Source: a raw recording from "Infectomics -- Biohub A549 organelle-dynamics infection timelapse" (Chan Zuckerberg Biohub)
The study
Live human lung adenocarcinoma A549 cells carrying fluorescent reporters were imaged in 3D over time on Mantis, a combined label-free and light-sheet microscope, in three conditions: uninfected, dengue virus at MOI 5 and Zika virus at MOI 5. Each condition has one well and 81 fields with this marker. The archive was made to record organelle dynamics during infection.

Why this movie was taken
It is one field of the dengue well, not chosen for what it shows. Left: fluorescence, green = CAAX-mScarlet (plasma membrane), magenta = H2B-IFP (nucleus). Right: label-free phase of the same field, one plane. There are 11 frames, 120 min apart, from 5 to 25 h after infection (taking the archive's 'hours post perturbation' as the first frame), at 0.260 µm per pixel. Fluorescence is a projection that may not span the cells' whole depth, reduced in size and shown at gamma 0.7; the brightest parts can saturate. Bleaching, drift and focus were not corrected. No channel reports which cells are infected, and fields of a well can overlap, so they are not independent replicates.

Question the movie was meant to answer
What, if anything, changes in the cells' shape, membrane, nuclei, number and behaviour over this period in the dengue well, and does it differ from the uninfected and Zika wells?

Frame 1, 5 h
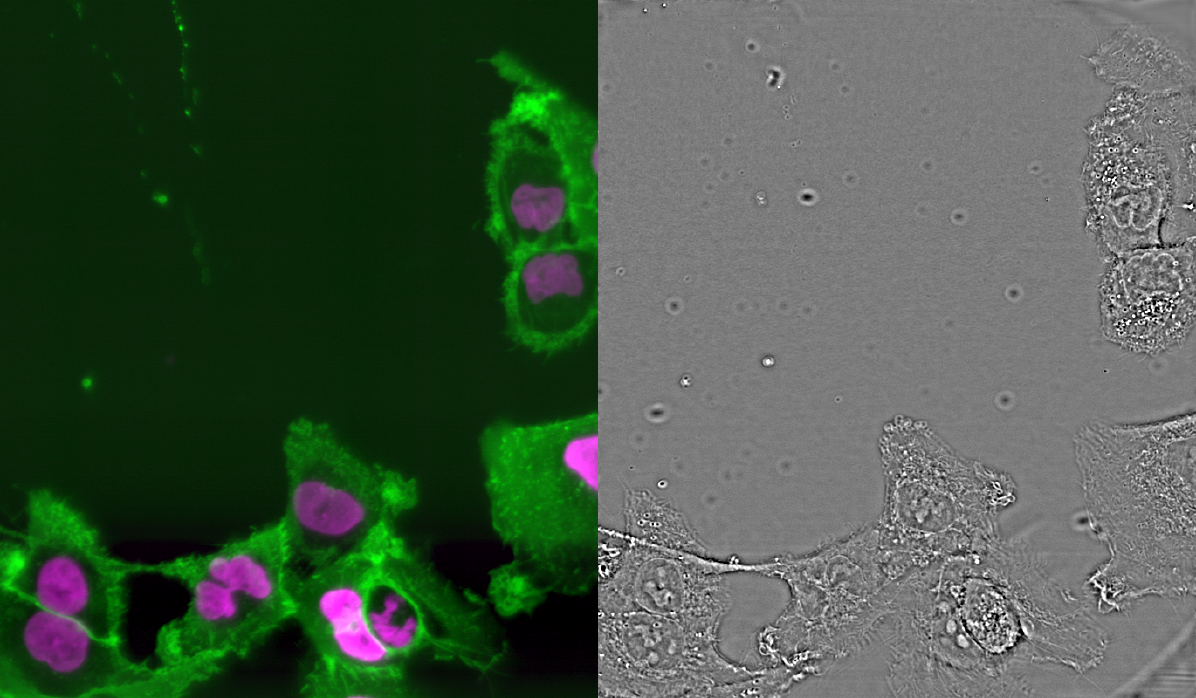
These are A549 cells, migratory lung epithelial cancer cells that dengue readily infects. CAAX-mScarlet, lipid-anchored mainly in the inner leaflet of the plasma membrane, traces their edges and contacts, and H2B-IFP marks chromatin. In other work, dengue enters by endocytosis and replicates on remodelled ER beside the nucleus, with new virions typically released from around half a day onward. At 5 h any infected cell is therefore probably early in that cycle, so oddities here need not be viral. The movie asks whether shape, adhesion, division or survival change later.

The cells are mostly attached and spread, in small groups bordering bare substrate. They keep ruffled or spiky margins, and two neighbours share a sharp membrane junction. Beaded lines of membrane on the empty substrate are probably trails left by a cell that migrated away. Nuclei vary: most are smooth ovals, but one is deeply lobed and two in the upper group are indented, plausible in an aneuploid line. In the lower cluster, a rounded, granular cell holds clumped chromatin, and the bright nucleus beside it is bent around it. That could be a dying cell, perhaps engulfed by its neighbour, or one in mitosis; later frames should help decide.

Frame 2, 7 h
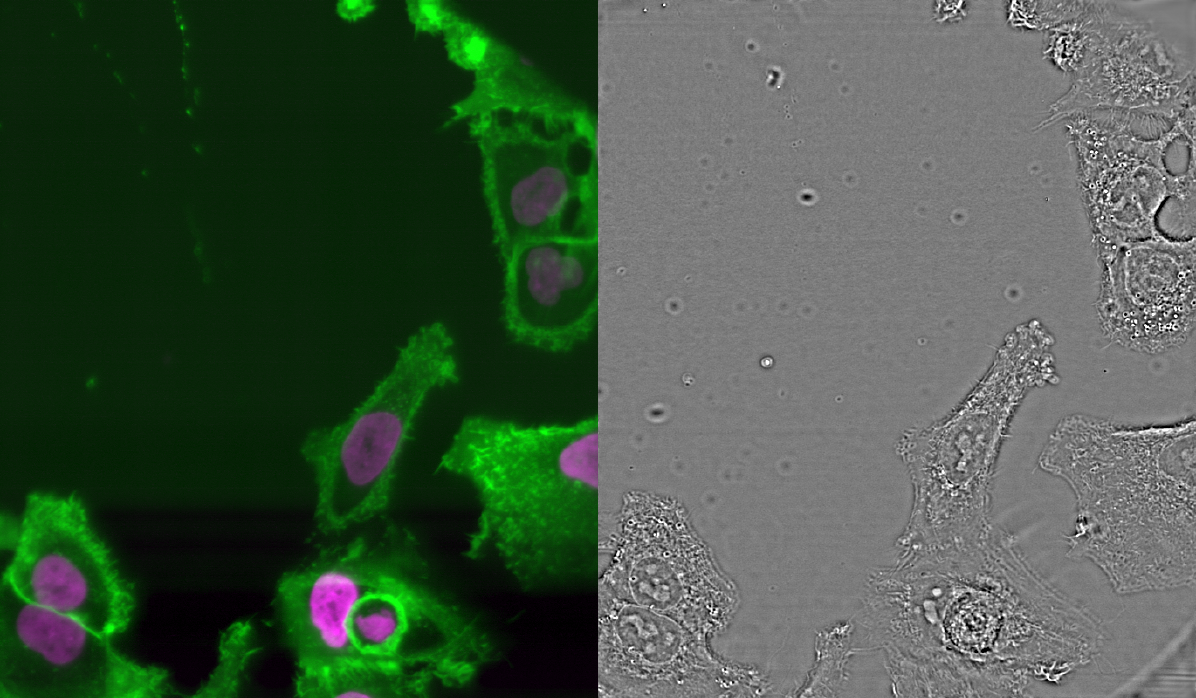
Migration dominates this interval: the group at the bottom is breaking up as its cells polarise and crawl. The oval-nucleus cell has moved about one nuclear length onto bare substrate, stretching from a broad triangle into a spindle with a ruffled front. Its rear has narrowed, and CAAX-positive scraps lie between it and its former neighbour, probably retraction fibres. The lobed-nucleus cell has left its place. The large cell beside them withdrew its lower ruffled lobe and pushed out a new one above, so its front is being reoriented.

The rounded cell has shrunk and its clumped chromatin has collapsed into one mass inside a bright, closed CAAX ring, with the neighbour's nucleus still pressed against it. It shows no sign of dividing, which favours a cell engulfed and dying over mitosis, whether by entosis or uptake of a dying cell.

In the upper group, rounded gaps have opened beside one cell, probably where contacts loosened. None of this points specifically to dengue.

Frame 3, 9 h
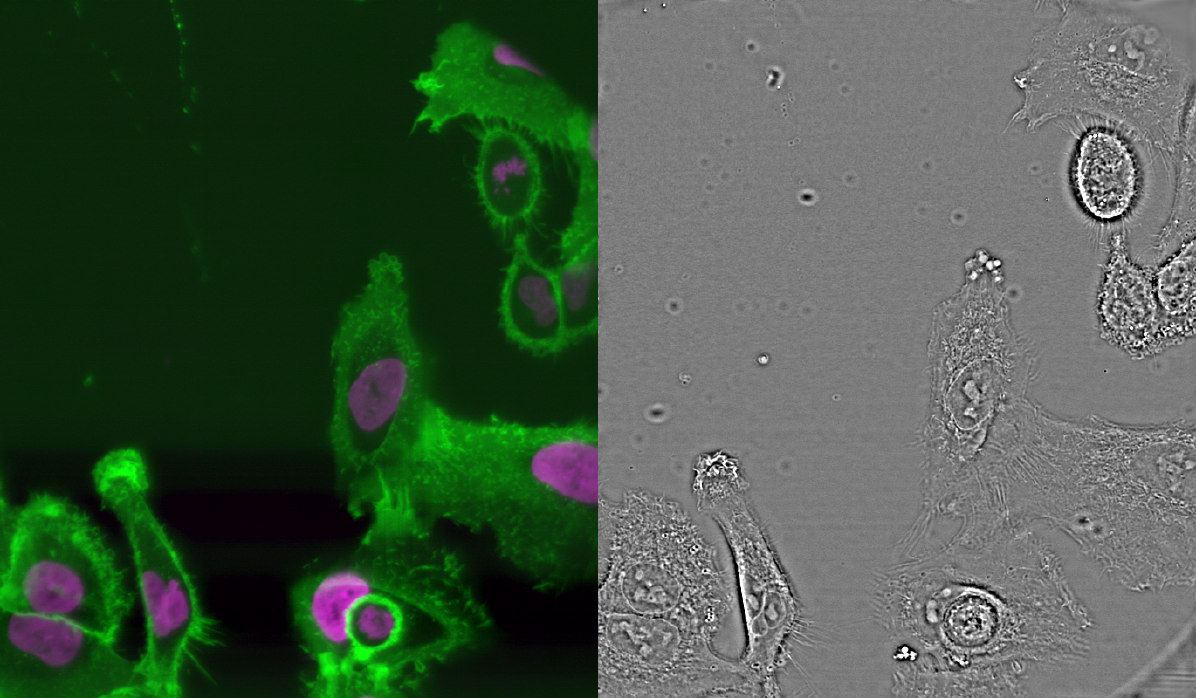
A cell in the upper group has entered mitosis. It has rounded up, so it stands out strongly in phase, and its H2B is condensed into an irregular, roughly central mass with no interphase outline, fitting prometaphase or early metaphase. CAAX-positive retraction fibres radiate from it, probably still anchored where it was spread at 7 h. This cell at least can still enter division in the dengue well, whether or not it is infected.

Migration continues. The large cell has extended its lobe to meet the oval-nucleus cell, and membrane strands bridge toward the cell holding the rounded body. A spindle-shaped cell with a lobed nucleus has crawled up from below behind a thick, ruffled front, possibly the lobed-nucleus cell returning.

The enclosed cell is slightly smaller and its host's nucleus is now a crescent around it, strengthening the cell-in-cell reading. Its chromatin, however, is a mottled mass filling more of the ring, so "collapsed" overstated its decay and death is unproven.

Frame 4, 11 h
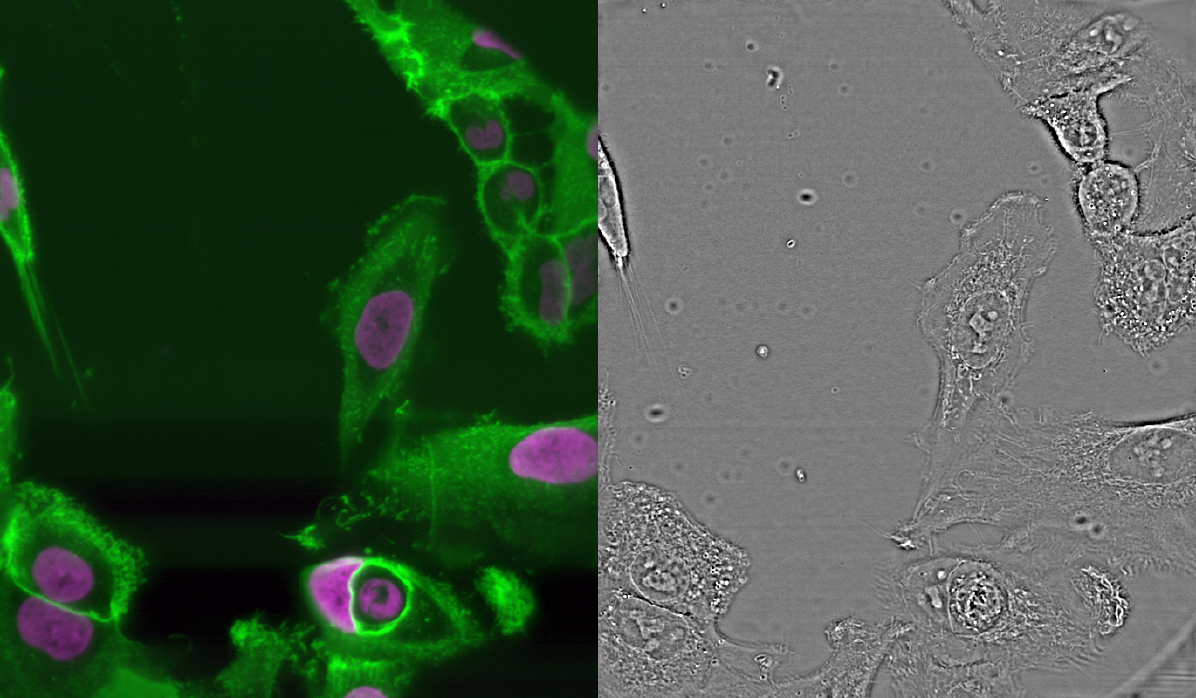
The mitotic cell in the upper group has divided. Two small, rounded cells, still touching, now occupy its place, each with a small H2B nucleus, one clearly notched, as expected when chromatin has just decondensed after anaphase. Both cells keep spiky margins and sit against their neighbours, so they have not yet fully respread. Division therefore finished within about 2 h, with no sign of mitotic arrest, although the cell's infection status is unknown.

Below, the oval-nucleus cell has advanced about one nuclear length, broadening its front into a lamella while its rear narrows. Membrane strands linking the large cell to the host have gone, leaving CAAX-rich scraps, probably from retraction. The lobed-nucleus spindle cell has left; a spindle trailing long retraction fibres at the opposite edge could be it, but identity is uncertain.

The enclosed cell's compartment has enlarged, so its shrinkage was not progressive. Its chromatin is rounded with a dark centre, and the host nucleus is flattened against it. Swelling could reflect a living inner cell or a filling vacuole.

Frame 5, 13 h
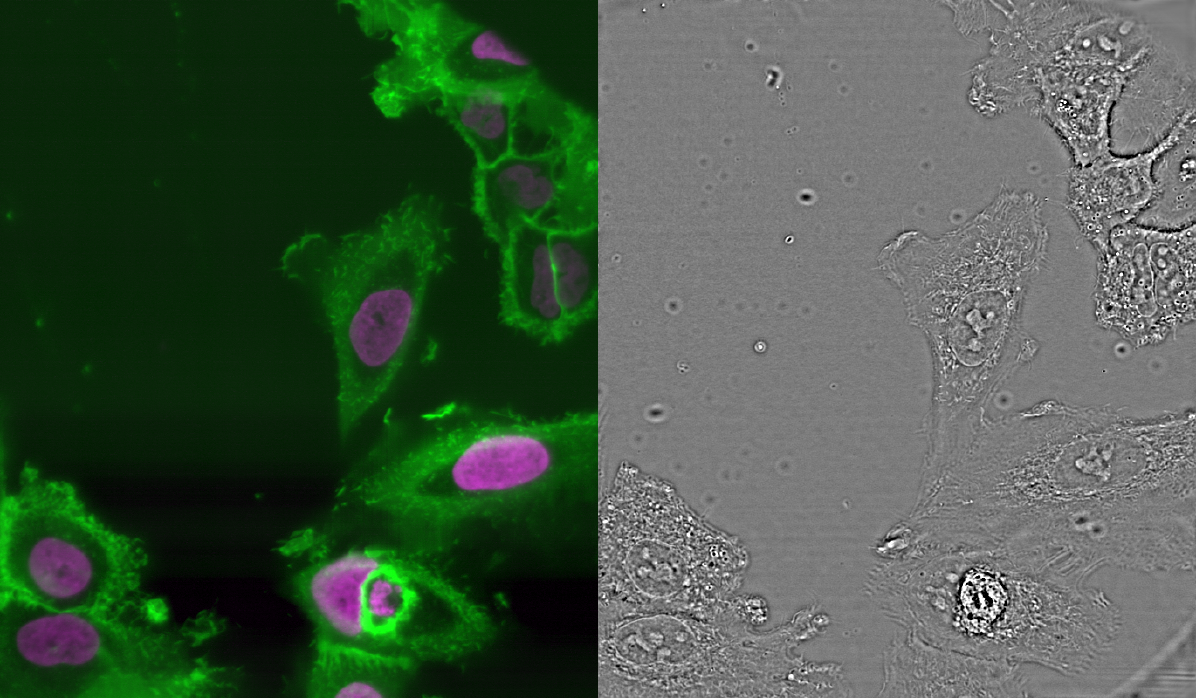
The enclosed cell is now contracting or breaking down inside its host. Its compartment has shrunk, the thin CAAX ring has become thick and uneven, and the H2B is a smaller, clumped, indented mass. Phase contrast there has risen sharply, consistent with dense contents. Probably inner-cell and vacuole membranes are crumpling together as the cell dies, although contraction of a living inner cell would also fit. The swelling at 11 h was therefore transient. The host nucleus stays indented but intact, and the host remains spread.

The two daughters have flattened into the upper group, with larger nuclei and broader contacts. Respreading within about 2 h supports completed division with adhesion intact.

The oval-nucleus cell has nearly stopped: its nucleus barely moved, while a second ruffled lobe splits its front, as if choosing a new direction. The large cell's nucleus has advanced about half its length toward the lobe. The spindle at the edge has left view. No change is clearly attributable to dengue.

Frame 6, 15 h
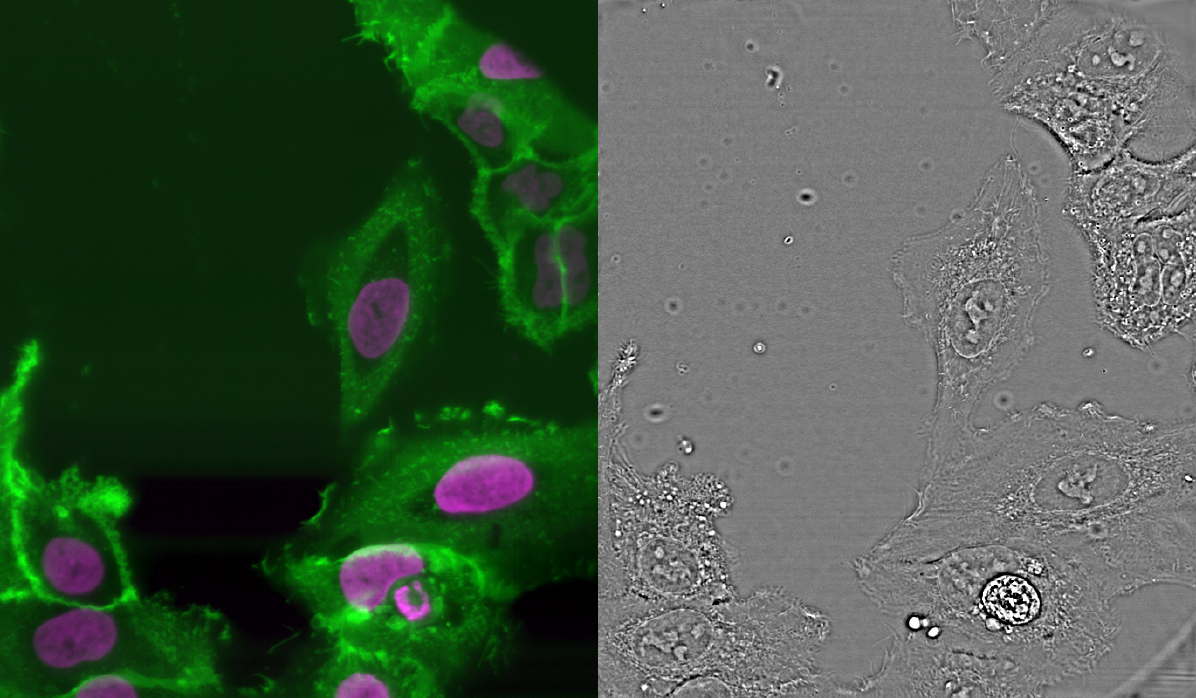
The engulfed cell is now probably being digested inside its host. Its thick CAAX ring has largely gone, leaving a thin, patchy rim, while the CAAX signal inside the body has risen above its earlier level. The reporter has therefore probably spread from the membranes into the contents, as expected if the inner cell's membranes are breaking down; simple quenching or loss of focus would not brighten the interior, although autofluorescent contents could. H2B has condensed into a small, bright ring with a dark centre, and phase shows a smooth, round body packed with refractile granules. Together these favour death and degradation in a vacuole over a contracting live cell. The host's nucleus has filled out into a bean with a smaller notch, as expected if pressure on it eased; the host remains spread and has shifted toward the large cell.

The oval-nucleus cell has resolved its split front: the side lobe lost its ruffles and the other tapers toward the upper group, although the nucleus barely moved. In the lower left pair, the upper cell has narrowed and gathered its ruffles into a new front, beside a long process from a neighbour. These remain ordinary migratory changes, not a dengue signature.

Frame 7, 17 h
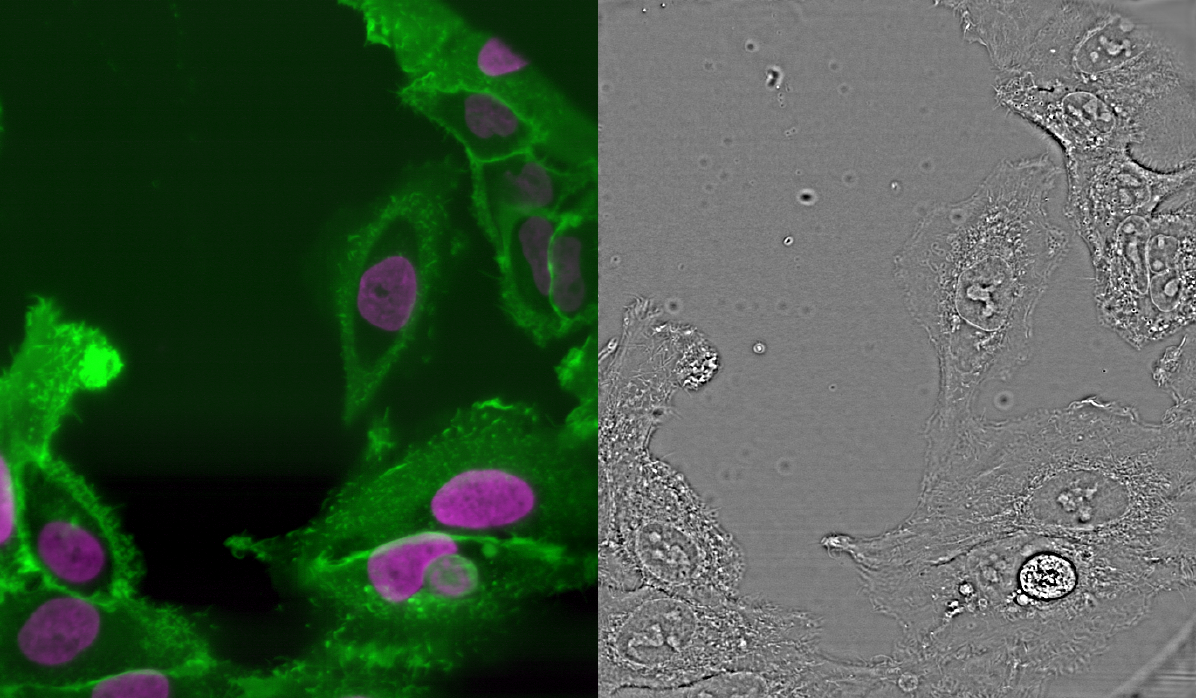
The engulfed cell's chromatin is now dispersing, which strengthens the case for digestion inside the host. Its H2B has gone from a small, bright ring to a pale disc covering roughly four times the area and overlapping diffuse CAAX signal, while the host nucleus beside it stays nearly as bright, so bleaching is an unlikely cause. Much of the fading is therefore spreading: the condensed nucleus has probably broken down and its contents mixed through the body, and loss of the reporter itself is not yet shown. Phase still shows a compact, granular sphere of similar size, so internal breakdown is probably advancing faster than the vacuole shrinks. The host remains spread, meeting the large cell along a sharper junction, and a ruffle-tipped process extends from this pair into the bare gap.

The neighbour beside the lower left pair has widened its long process into a lamella, and its nucleus has edged into view. A dense, CAAX-rich knob tips it, probably folded ruffles, although clustered blebs are possible. The upper cell of the pair no longer has the ruffled tuft, so that "new front" was transient or belonged to this neighbour. Nothing here distinguishes infected cells.

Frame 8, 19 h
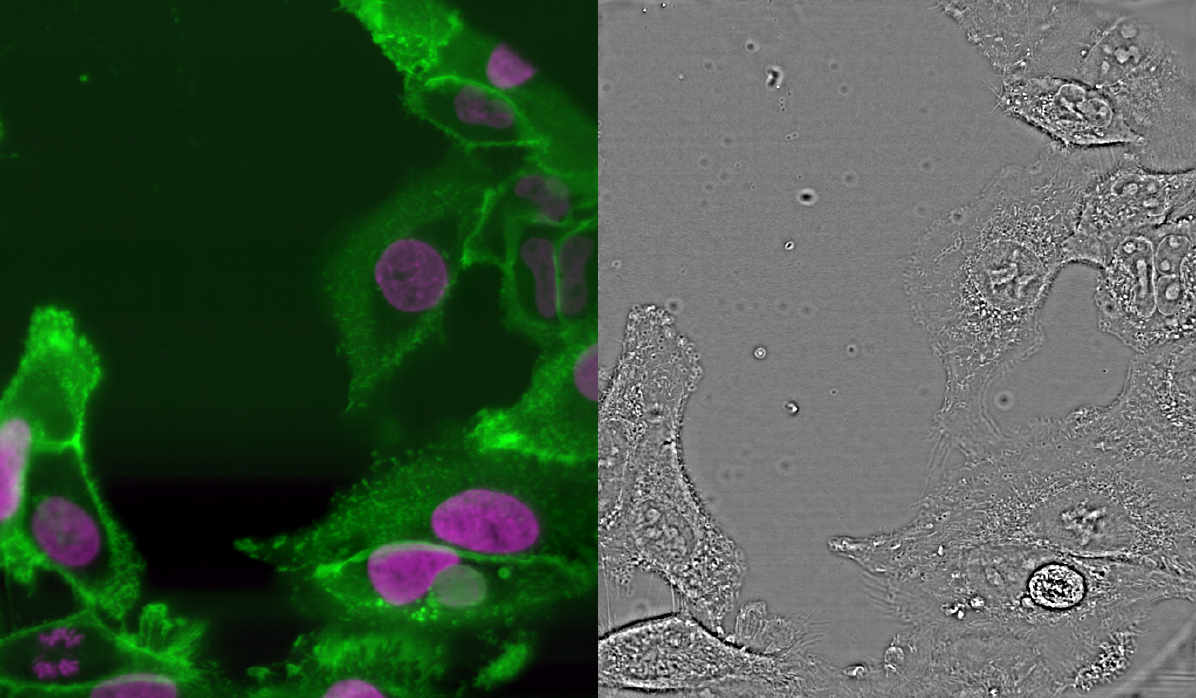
A second cell, the lower one of the lower left pair, has reached mitosis, probably early anaphase. Its smooth oval nucleus has become two parallel, ragged bands of condensed H2B about 8 µm apart inside one CAAX outline, although a disordered prometaphase is possible. It entered mitosis within 2 h and pulled back from its upper neighbour, leaving fine retraction fibres across a new gap. Division therefore still occurs late in the dengue well, whatever this cell's infection status.

The neighbour beside that pair has lost its dense knob and now ends in a blunt, ruffled front, with a sharp junction to the upper cell. This transience favours folded ruffles over lasting damage.

The oval-nucleus cell has broadened and joined the upper group, where contact probably redirects its migration. Another cell has advanced from the side behind a ruffled front to meet the large cell.

The engulfed cell no longer shows structured chromatin. Its H2B signal is an even, pale disc, dimmer than at 17 h but still well above the host's cytoplasm, so its nucleus has lost its form while some reporter, or autofluorescence, remains. The diffuse CAAX signal has not dimmed and the granular sphere persists in phase, so digestion of the contents is probably slow.

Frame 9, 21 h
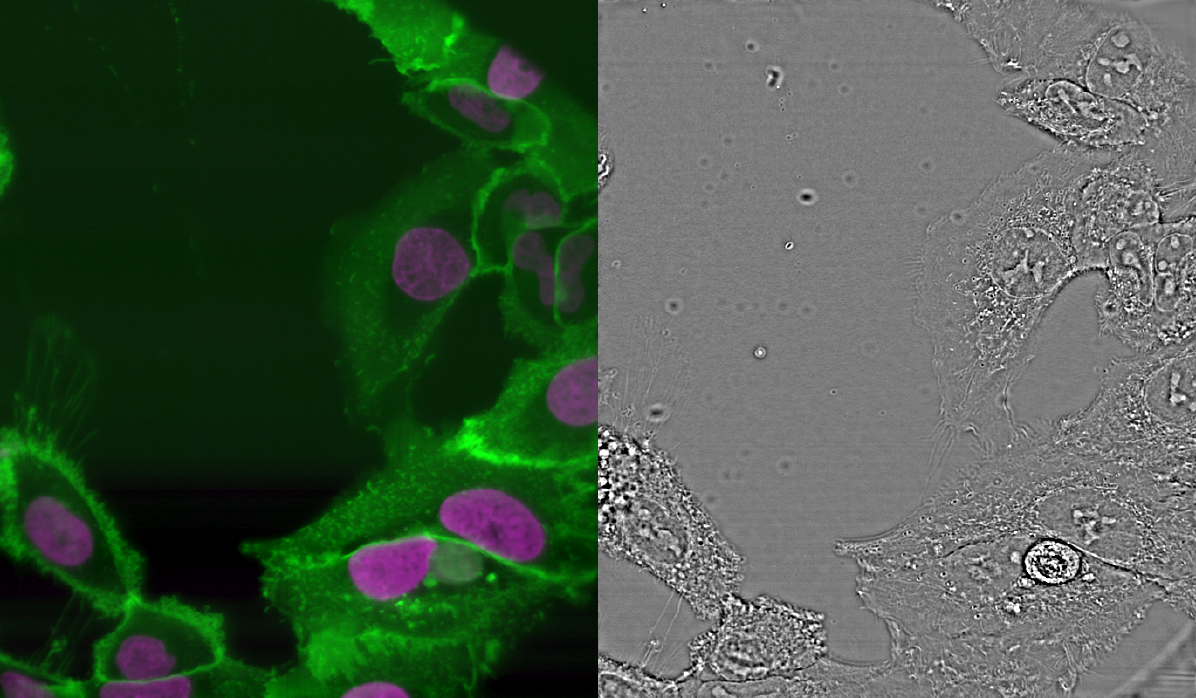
The neighbour beside the lower left pair is probably beginning to die. It has withdrawn its whole ruffled lobe, and the large nucleus seen at the field's edge at 19 h is replaced by two small H2B spots, as expected if chromatin has condensed into fragments, although most of the cell may have moved out of view. Fine CAAX-positive retraction fibres fan across the substrate it covered, so the lobe contracted while its tips stayed anchored. Coarse, beaded, high-contrast phase now sits at that edge, probably its rounded or blebbing body. Mitotic rounding is less likely, because mitosis would keep one larger chromosome mass. Death would not by itself show virus-induced damage.

The second mitosis has probably finished. Where the early-anaphase cell lay at 19 h, a small cell with a compact, slightly notched nucleus now forms a bright junction with the upper cell of the pair, and the other daughter may be the nucleus cut off at the lower left edge. This supports anaphase over a disordered prometaphase, with no arrest.

The host has spread a ruffled lamella into the gap beside the earlier process. Its granular sphere now shows a denser core inside a pale rim in phase, consistent with shrinking contents.

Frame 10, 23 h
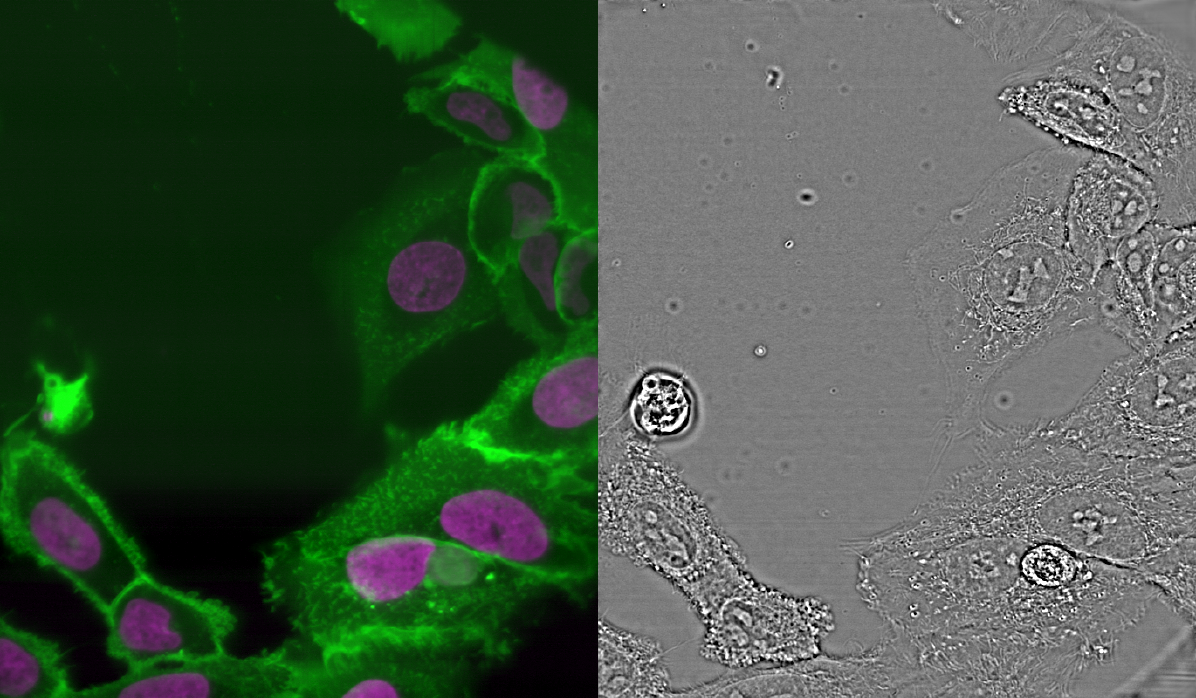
A cell beside the lower left pair is probably dying. A rounded body now sits where the retraction fibres fanned out at 21 h, most likely the neighbour that withdrew its lobe. Phase shows it packed with coarse, refractile contents and bearing a bleb-like vesicle. Its CAAX-rich membrane has crumpled into a small, spiky mass, and the only distinct H2B is one spot about 4 µm across, far smaller than a nucleus. Mitosis would normally leave a larger chromosome mass, so apoptosis with nuclear breakdown fits better, although part of the chromatin could lie outside the projected depth or a dying cell could have drifted in. A strand still tethers it toward the pair. Dengue can kill A549 cells in other work (PMC3817122), but one death of unknown infection status is not evidence of viral killing.

The adjacent daughter is respreading, with a larger, notched nucleus and a sharp junction to the upper cell, so the death has not disrupted that contact.

The host has withdrawn its pointed process, while its granular sphere has shrunk slightly, consistent with continuing digestion.

